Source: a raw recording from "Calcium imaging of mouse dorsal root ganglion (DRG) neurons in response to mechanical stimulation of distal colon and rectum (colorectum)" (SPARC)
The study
The authors image ganglia from T12 to S1, ex vivo and still attached to the colorectum, to characterise how colorectal afferents respond to mechanical and chemical stimuli and where they lie.

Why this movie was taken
It is one of many recordings across mice, ganglia and stimuli, not chosen for what it shows. It films an L5 DRG from a female mouse, 18.5 weeks, zymosan group. The stimulus, read from the file name, is fluid flow along the colorectal lining (mucosal shear); onset times are not recorded. VGLUT2 sensory neurons express GCaMP6f (brighter when calcium rises); widefield. Only a small share of a ganglion's neurons serve the colon. Top: fluorescence as deposited, reduced in size. Bottom: same field, aligned, each spot's rise over its baseline relative to its surroundings (black none, white 4%), lightly smoothed. It hides field-wide changes; focus shifts, movement or debris can light it up, and rings or crescents are probably dust. 175 frames, one in 12 kept, 0 to about 35 s (timed from the mouse's other recordings); brief events can be missed. Scale unknown.

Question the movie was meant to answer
Do any neurons in this ganglion change calcium during the recording, and if so which, when and for how long?

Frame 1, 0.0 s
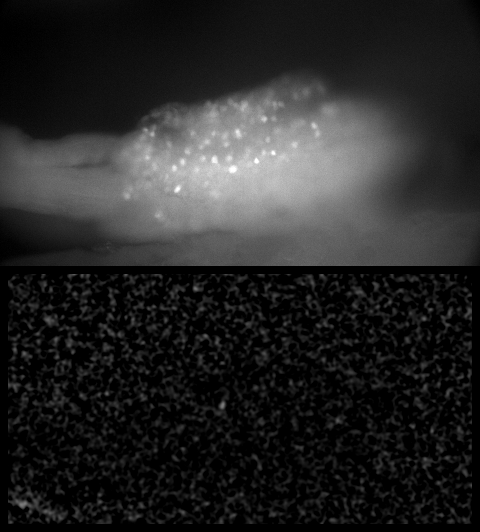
This is an L5 dorsal root ganglion, a cluster of sensory cell bodies whose axons split, one branch reaching peripheral tissue and the other the spinal cord. A colorectal afferent fires when its endings in the gut wall are deformed or chemically excited. Spikes reaching the soma open voltage-gated calcium channels, and GCaMP6f brightens, then fades over a second or so as calcium is cleared. Mucosal shear should engage endings near the lining, and in mice zymosan is used to sensitise such afferents. L5 mostly serves the hindlimb, with colonic input concentrated in L6–S1 and the thoracolumbar ganglia, so few or no responders would be unsurprising.

The ganglion looks largely at rest. Dozens of VGLUT2 somata stand out along one side of it, beside a nerve or root trunk, but their differing brightness probably reflects indicator level, resting calcium and depth rather than firing. The hazy, cell-poor remainder is probably axons and out-of-focus tissue. On the rise map almost everything is noise. One soma-sized spot in the middle of the neuron field is faintly above baseline, possibly a neuron with slightly raised calcium, though a small shift of a bright cell could mimic it. The weak patch in tissue beyond the ganglion is unlikely to be neuronal.

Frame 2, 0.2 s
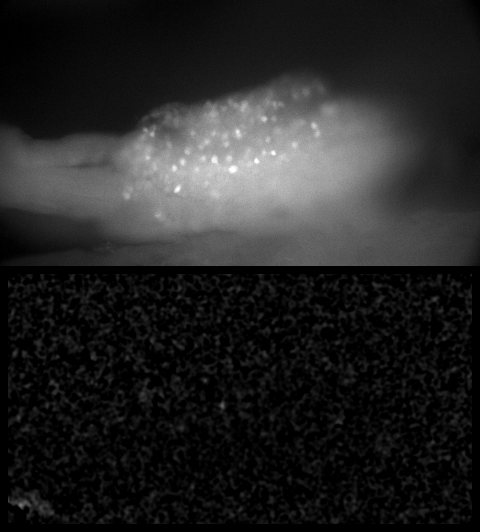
The ganglion stays quiet: over this fifth of a second no neuron shows a new calcium rise, and the VGLUT2 somata keep their relative brightness. The faint soma-sized spot in the middle of the neuron field is still there but a little weaker. Its persistence in one place makes pure noise less likely. It could be a neuron clearing calcium after a few spikes fired before the recording began, but the drop is close to the background flicker, and a slight shift of a cell would look the same.

The patch beyond the ganglion, in tissue below the nerve trunk, stands out more only because the flicker around it has fallen; it has not itself grown stronger. It has a ragged edge with a dark border rather than the outline of a soma, so this is probably tissue shifting slightly, perhaps from fluid movement, rather than cells firing. Nothing yet points to colonic afferents being recruited, and whether shear has begun cannot be told from these frames.

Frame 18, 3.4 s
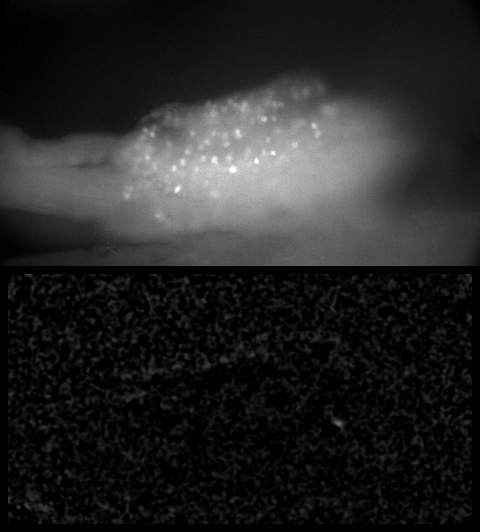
Most of the ganglion stays quiet, but one small site now rises above the flicker, more probably through a local movement than through a neuron gaining calcium. It lies in the hazy, cell-poor part of the ganglion, just beyond the last distinct somata on the side away from the trunk. It is faint at 2.8 s and clear at 3.4 s, but the tissue immediately beside it darkens by about as much as the site brightens, roughly 3% each way. Calcium entering a soma would brighten the cell without dimming its neighbour, whereas a small structure sliding sideways does both. The ganglion as a whole also dims by up to 1% from about 3.2 s and a faint band follows its upper edge, so its focus or illumination is disturbed at the same moment. No soma is visible at the site.

The spot in the middle of the neuron field fades over the first second and a half and is lost by about 1.6 s. A neuron clearing calcium after spikes fired before the recording would behave this way, though the event is weak. The patch beyond the ganglion comes and goes and is weaker now, which fits movement better than firing.

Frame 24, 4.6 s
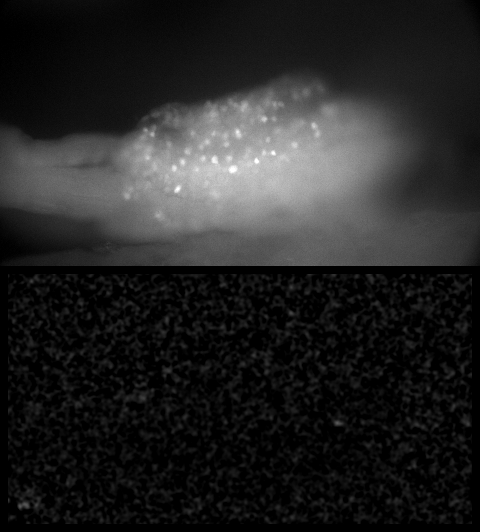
No neuron is convincingly active, and the site in the hazy, cell-poor part of the ganglion is only partly returning toward baseline. It is strongest at about 3.6 s, falls by roughly a third by 4.4 s and then stops falling, so at 4.6 s it still stands well above the flicker. A single short burst should leave a smooth loss as the cell pumps out calcium and GCaMP6f releases it, and this stalled decline does not match that.

The site is still elongated and paired with a darkened strip beside it, which keeps a shifting structure the better explanation. The band along the ganglion's upper edge fades as the brief dimming of the ganglion recovers at about 4.2 s, so at least part of the change came from tissue settling back. The distinct VGLUT2 somata remain steady, with no sign of a group of afferents being recruited, and the patch beyond the ganglion still flickers, probably through movement.

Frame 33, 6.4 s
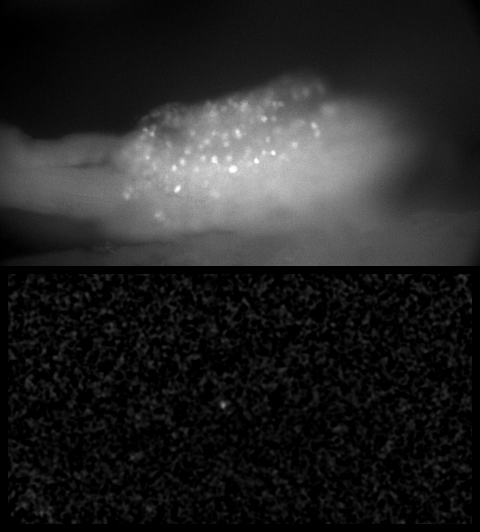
A neuron in the middle of the VGLUT2 soma field is probably gaining calcium, and it is the most convincing candidate so far. Its site is close to background at 5.8 s, faint at 6.0 s and clear at 6.4 s. The signal is compact, soma-sized and sits among distinct cell bodies. A few spikes opening calcium channels would suffice for such a small rise. It lies where the spot was raised at the start, so it is probably the same cell, and how it decays will be the test.

The ganglion itself jolts slightly at 6.0–6.2 s and settles in a new position, probably because flow or pressure reached the attached gut. A jolt at the same moment could mimic a calcium rise, but the displacement is too small to change this spot by more than about 1%, it has no darkened partner beside it, and it keeps strengthening once the ganglion is still. The cell may therefore have been excited by the same disturbance, though one coincidence cannot show it.

The site in the hazy region strengthens again at 4.8–5.4 s and is lost by 6.0 s. It still brightens against a darkened neighbour, so movement remains more likely than repeated firing. The other somata stay steady, so a group response to shear is not evident.

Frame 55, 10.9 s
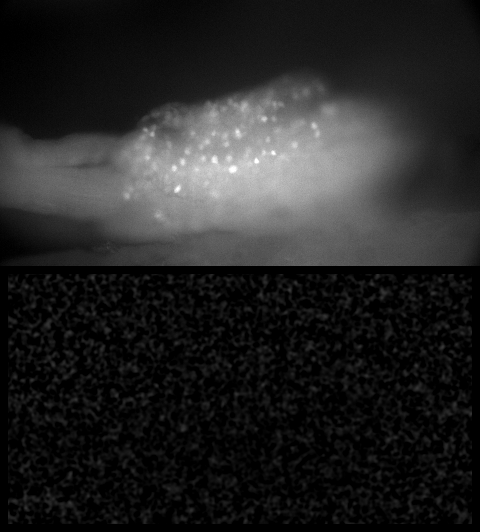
The neuron in the middle of the soma field has probably finished a bout of activity and cleared its calcium. Its compact signal dips slightly at 7.2 s, is strongest around 7.6–7.8 s, falls to half by about 9.3 s and reaches the flicker by 10.3 s. Being raised for about 4 s, longer than a few spikes at the start would normally give, suggests firing was repeated or sustained, with pumps and buffers lowering calcium once it stopped. The smooth decay passes the test set earlier and favours a real response, although the rise is only 2–3%. The ganglion holds its new position while the signal falls, so movement back does not explain the loss.

The site in the hazy region now appears in two neighbouring places in turn: at about 7 s it lights up roughly a soma's width from where it was, and at 8.4–9.4 s it is back in the original place. One structure hopping between two positions explains this, whereas a fixed neuron would not move. All other somata stay steady, so at most one cell has responded, and without an onset time it cannot be firmly tied to shear.

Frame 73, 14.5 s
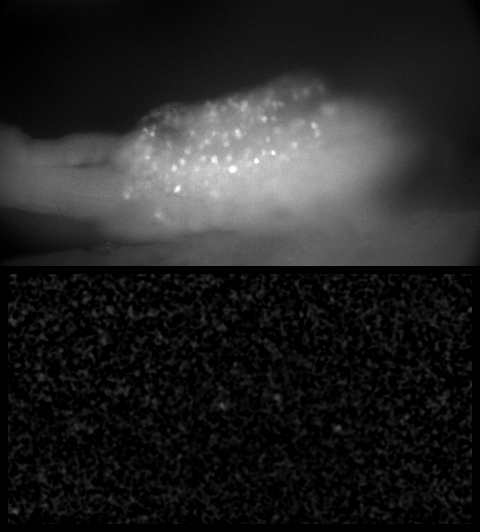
A neuron in the middle of the VGLUT2 soma field is probably having a second, weaker bout of activity. Its compact signal is at background near 11.9 s, climbs from about 12.3 s, levels off by 13.3 s and is still held at 14.5 s. It lies where the earlier bout was, so this is probably the same cell. Holding calcium up for more than a second at a steady level suggests low-rate firing, with entry through calcium channels roughly matching extrusion.

A second, diffuse signal builds further along the soma field, rising slowly from about 12 s and clear by 13.7 s. A deeper neuron gaining calcium slowly could look like this, as could a small change of focus, and the two signals overlap without sharing a time course.

The hazy-region site flares at 11.3–12.1 s and again at 12.9–13.5 s, then at 14.5 s lights up in its other, neighbouring position. It remains a structure moving back and forth rather than a firing cell, and the middle neuron's smoother rise does not follow it. The other distinct somata stay steady, with no broad recruitment by shear.

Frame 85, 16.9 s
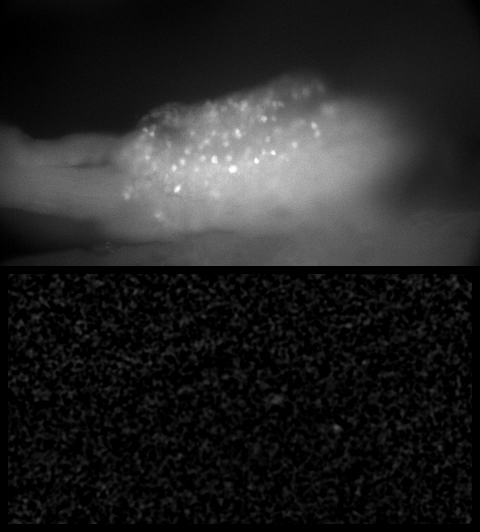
The neuron in the middle of the VGLUT2 soma field has probably ended its second bout and cleared its calcium. Its compact signal is highest at 15.3 s, falls to half by about 16 s and is at the flicker by 16.9 s, so this bout lasted about 4 s, much like the first. Two similar small rises would suit bouts of low-rate firing, with extrusion and buffering restoring calcium after each.

The diffuse patch further along the soma field outlasts it, clearest around 15.1 s and still raised at 16.9 s. It overlies a dim, blurred cell body, so it could be a deeper, out-of-focus neuron with sustained activity, although a slow focus drift could look the same. The hazy-region site is lost at 14.9 s, wavers, and returns at 16.9 s in its second position, as a moving structure would. These separate time courses argue against one shared tissue movement behind all three. The other somata stay steady, and no wider recruitment by shear is evident.

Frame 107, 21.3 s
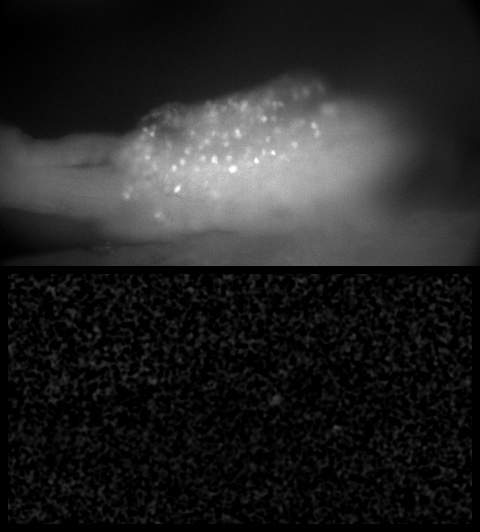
The one neuron-like signal still raised is the patch further along the VGLUT2 soma field, where a cell may be holding its calcium slightly high. Rather than continuing to fade after 16.9 s, the patch stays faint through 19.9 s, then is a little clearer and more compact at 20.5 and 21.3 s. It has now lasted about 7 s, far longer than GCaMP6f would take to decay after one brief burst, so a neuron there would need ongoing low-rate firing or slow calcium clearance. Its tighter outline makes a single soma somewhat more plausible, but no cell visibly brightens in the fluorescence, and a slow focus or position drift remains possible.

The neuron in the middle of the field shows no third bout. The hazy-region site is lost at 17.7 s and only flickers back weakly, still fitting debris or movement. All other somata stay steady, so shear has not visibly recruited a group of afferents.

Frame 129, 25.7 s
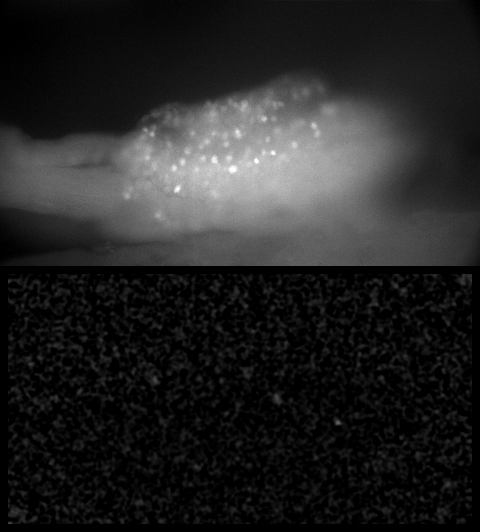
A different neuron has probably fired a brief burst, the cleanest transient so far. Its site, among the last sparse somata on the side opposite the ganglion's upper edge, is at background at 22.7 s, barely raised at 23.5 s, strongest at 23.9–24.1 s, about half as strong by 25.1 s and close to background by 25.7 s. The rise in about half a second and a decay with a half-time near 1 s suit a few spikes admitting calcium, followed by clearance and GCaMP6f unbinding. The signal is compact, soma-sized and stays in one place with no darkened neighbour, which counts against passing debris, but no sharp cell body is visible there, so the neuron would have to be dim or deep.

The patch further along the soma field persists, now about 12 s after it appeared. Sustained low-rate firing could hold it there, but slow drift remains possible. Two weaker signals have crept above the flicker, one on an upper soma since about 23.5 s and one at the upper shoulder near the trunk since about 24.5 s; their slow rise makes drift as likely as calcium. The hazy-region site still switches between its two positions, as a moving structure would. Even if the lower cell answered shear, recruitment is sparse.

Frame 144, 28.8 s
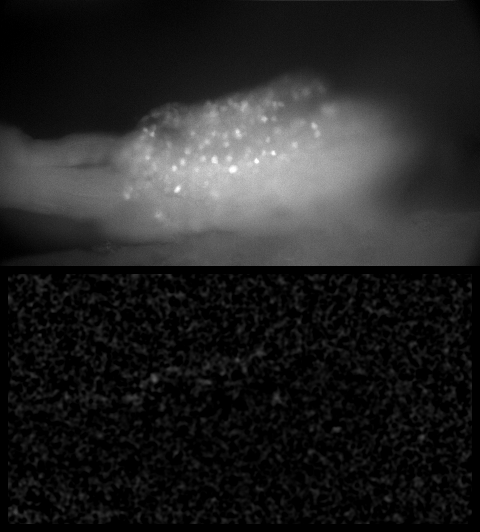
The dim neuron among the sparse lower somata has probably fired again. Its signal returns at 27.8 s, peaks at 28.2 s and sinks to the flicker by 28.8 s, in exactly the place of the 24 s transient but about 60% as strong and shorter. A repeat at one fixed spot, with a similar quick rise and fall, favours a few more spikes in the same cell over drifting debris.

The whole ganglion slips slightly between 28.0 and 28.6 s, back toward where it lay before the jolt at 6 s, perhaps because flow or pressure on the gut was released. The transient begins just before the slip and is larger than so small a displacement would produce, but the overlap makes this repeat less certain than the first. The slip also explains the streaks that appear along the upper edge.

The patch further along the VGLUT2 soma field stays raised through 28.8 s with no clear decline. The weak signal at the upper shoulder near the trunk persists, as does the one on an upper soma, and both were present before the slip, so it cannot account for all of them; slow drift remains possible. The hazy-region site still flickers. No group of somata is recruited.

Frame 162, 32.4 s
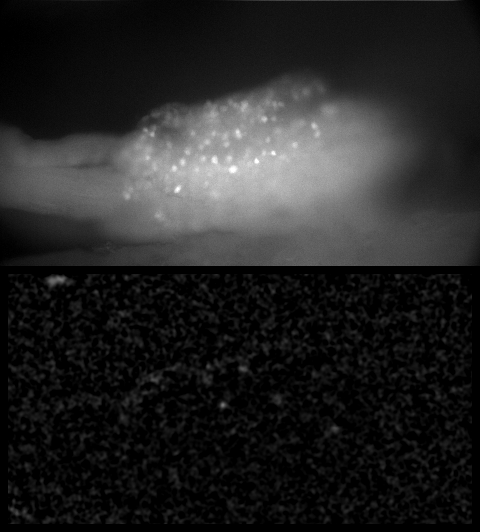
A neuron in the middle of the VGLUT2 soma field has probably fired again, at the same place as the cell with the two earlier bouts. Its compact signal is at the flicker at 30.6 s, clear by 31.2 s, strongest at 31.8 s and down by about a third at 32.4 s. A rise over roughly a second followed by partial loss fits repeated spikes admitting calcium through voltage-gated channels, then extrusion and buffering. If it is the same neuron, bouts separated by a quiet gap of nearly 14 s suggest intermittent, possibly spontaneous firing as readily as a shear response.

The dim neuron among the lower somata probably has a third, weaker transient. Its spot is raised from about 29.8 to 31.4 s with two small peaks, at 30.0 and 30.8 s, and is back at background by 32.0 s, so it has finished as the middle cell reaches its maximum. The two cells are therefore not firing in step.

The signal at the upper shoulder merges into a band following the ganglion's edge, which points to movement there. The upper soma that brightened before this band formed stays raised and doubtful, and a further faint brightening near the edge at 31.6 s is probably part of the band. The patch further along the soma field lingers weakly, and the hazy-region site still hops. No group of somata is recruited.

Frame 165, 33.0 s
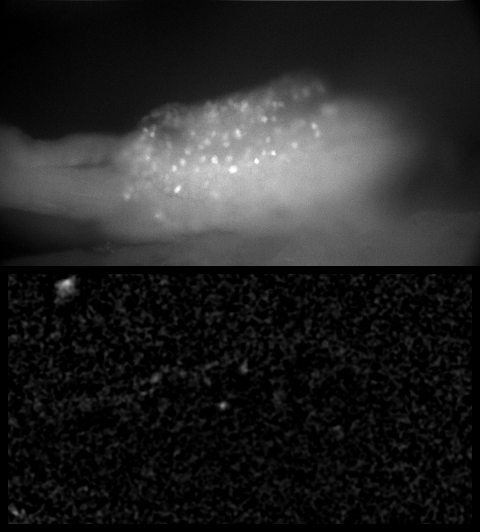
The neuron in the middle of the VGLUT2 soma field is probably being driven again before it has cleared its calcium. Its compact signal bottoms out at 32.4–32.6 s, having lost about a third of its height, and climbs back by 33.0 s. Such a partial fall and recovery fits a pause in firing followed by more spikes, with calcium entry overtaking extrusion again. It has now been raised for about 2 s, long enough that a few spikes at the start would largely have faded.

Slight tissue movement remains a rival explanation, because the ganglion's upper edge and trunk still show a thin band. The ganglion's position is almost steady, though, while the spot falls and rises, which favours the cell. The spot tightening at the upper shoulder lies on the band and is probably part of it, and the signal on an upper soma stays raised but doubtful. The patch further along the soma field sinks almost into the flicker, and the hazy-region site fades again. The strongest change lies outside the ganglion, where something, probably debris, drifts through the bath. No group of neurons is recruited.

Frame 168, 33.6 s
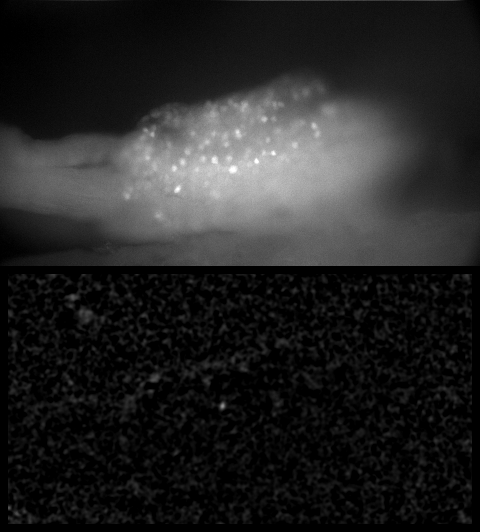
The neuron in the middle of the VGLUT2 soma field is still holding its calcium up, probably through continued low-rate firing. Its signal stays level in every frame to 33.6 s, so this bout has lasted almost 3 s. One brief burst should largely have faded by now, so a plateau implies that calcium entry is still offsetting extrusion.

Movement remains the main rival. The band along the ganglion's upper edge lengthens at 33.2–33.4 s and then weakens slightly, while the spot stays steady, which favours a calcium rise in one cell. However, the spot has also become narrower, as the margin of a slightly shifted soma might.

The signal on an upper soma falls by about half by 33.4 s. It has dipped like this several times since it appeared, so the fall does not decide between a fluctuating weak calcium rise and movement of the nearby edge. The object in the bath drifts on and dims, as debris would. The other somata stay steady, with no sign of wider recruitment by shear.

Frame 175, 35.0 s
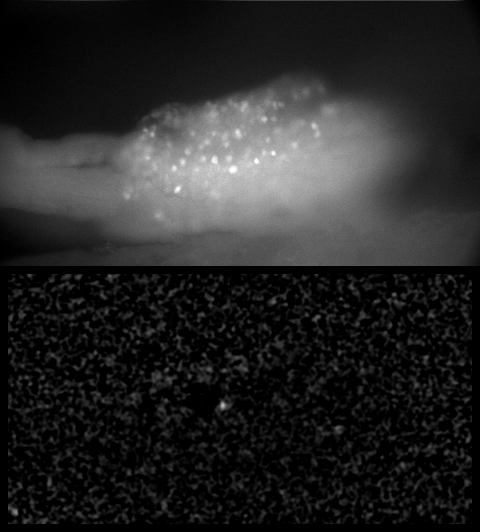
The neuron in the middle of the VGLUT2 soma field keeps its calcium raised to the end of the recording, probably by firing repeatedly. Its signal strengthens from 33.8 s to a second, higher peak around 34.2 s, about 4% above its quiet level, and is still high in the noisier last frame. This bout has lasted just over 4 s, about as long as the earlier two but stronger, and its decay is not captured. The spot has become rounder again and no neighbouring tissue darkens, which weakens my suggestion that it was a shifted soma's margin.

The drifting object in the bath approaches the ganglion's upper shoulder by 34.2 s. An arc flares there at 34.4–34.8 s and is largely gone by 35.0 s, as debris or edge movement would do, while the neuron's signal hardly changes. The signal on an upper soma has recovered and remains doubtful. The hazy-region site lights up in its second position.

Overall, one neuron is probably active in bouts, a second, dim one among the lower somata probably fired briefly up to three times, and the diffuse patch and upper soma are doubtful. No group is recruited, and without onset times shear cannot be separated from spontaneous firing.

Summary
DRG neurons relay gut signals as spikes; spikes that reach the soma open calcium channels, GCaMP6f brightens, and clearance dims it. Most VGLUT2 somata stayed steady for the whole 35 s. One site in the middle of the soma field was faintly raised at 0 s and faded by about 1.6 s, then rose at about 6.0–10.3 s, 12.3–16.9 s and from 30.8 s to the end. The place was the same each time, so this is probably one neuron firing in bouts of about 4 s. A second, dim site among the lower somata had a clear transient peaking near 24.0 s and two weaker ones near 28.2 s and 30.0–30.8 s. A diffuse patch further along the soma field built up from about 12 s and stayed weakly raised for over 20 s; an upper soma behaved similarly from about 23.5 s. The hazy-region site hopped between two neighbouring positions, one darkening as the other brightened, so it is movement rather than calcium. The whole ganglion jolted slightly at about 6 s and slipped back at about 28 s. Late changes at its edge and in the bath fit movement and debris.

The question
Largely answered. Two neurons probably change calcium. The middle one has three bouts of roughly 4 s, about 3, 2 and 4% above its quiet level, the last cut off by the end of the recording. The lower one has up to three transients of 1–2.5 s, about 3, 2 and 1.5%. Neither has a darkened neighbour, and the small displacements of the ganglion are too slight to produce them. The diffuse patch and the upper soma are doubtful because a slow drift could mimic them. None is obvious in the raw fluorescence, and no group is recruited. The other shear recording of this ganglion also shifts at about 4–6 and 28 s, so these shifts probably mark flow starting and stopping, but that is a guess. The middle cell's first full bout begins with the first shift; its other activity and the lower cell's first transient do not. So the movie cannot show that shear caused any of this, or that the active cells serve the colon. In an earlier study using the same kind of preparation only 7 of 791 colorectal afferents lay in L5, and none was of a shear-responsive class [PMC6513768].

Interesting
1. The middle neuron is active in bouts at irregular intervals, before and after the presumed flow. The same spot also brightens intermittently in a distension recording of this focal plane, which suggests ongoing discharge, perhaps promoted by zymosan, rather than a response specific to shear. Confidence that it is one active neuron is moderate to good; the cause is a guess. Logged flow, no-flow recordings and untreated mice would test it, as would silencing spikes with tetrodotoxin plus a blocker of resistant sodium channels.

2. The lower cell's three transients weaken in turn, and its second overlaps the ganglion's slip at 28 s. Fewer spikes each time, or an afferent excited by flow ending, could explain this. Confidence is moderate for the first transient and lower for the others. Repeated flow steps with logged onset and offset would separate these.

3. The diffuse patch stays raised for over 20 s, much longer than one burst should last: in such ganglia GCaMP6f separates single spikes at up to 4 Hz [PMC6513768]. It overlies a dim, blurred cell body, so it could be a deep neuron with sustained firing or slow calcium clearance, or focus drift. Confidence is low. Confocal or two-photon stacks with a calcium-insensitive reference marker would separate these.

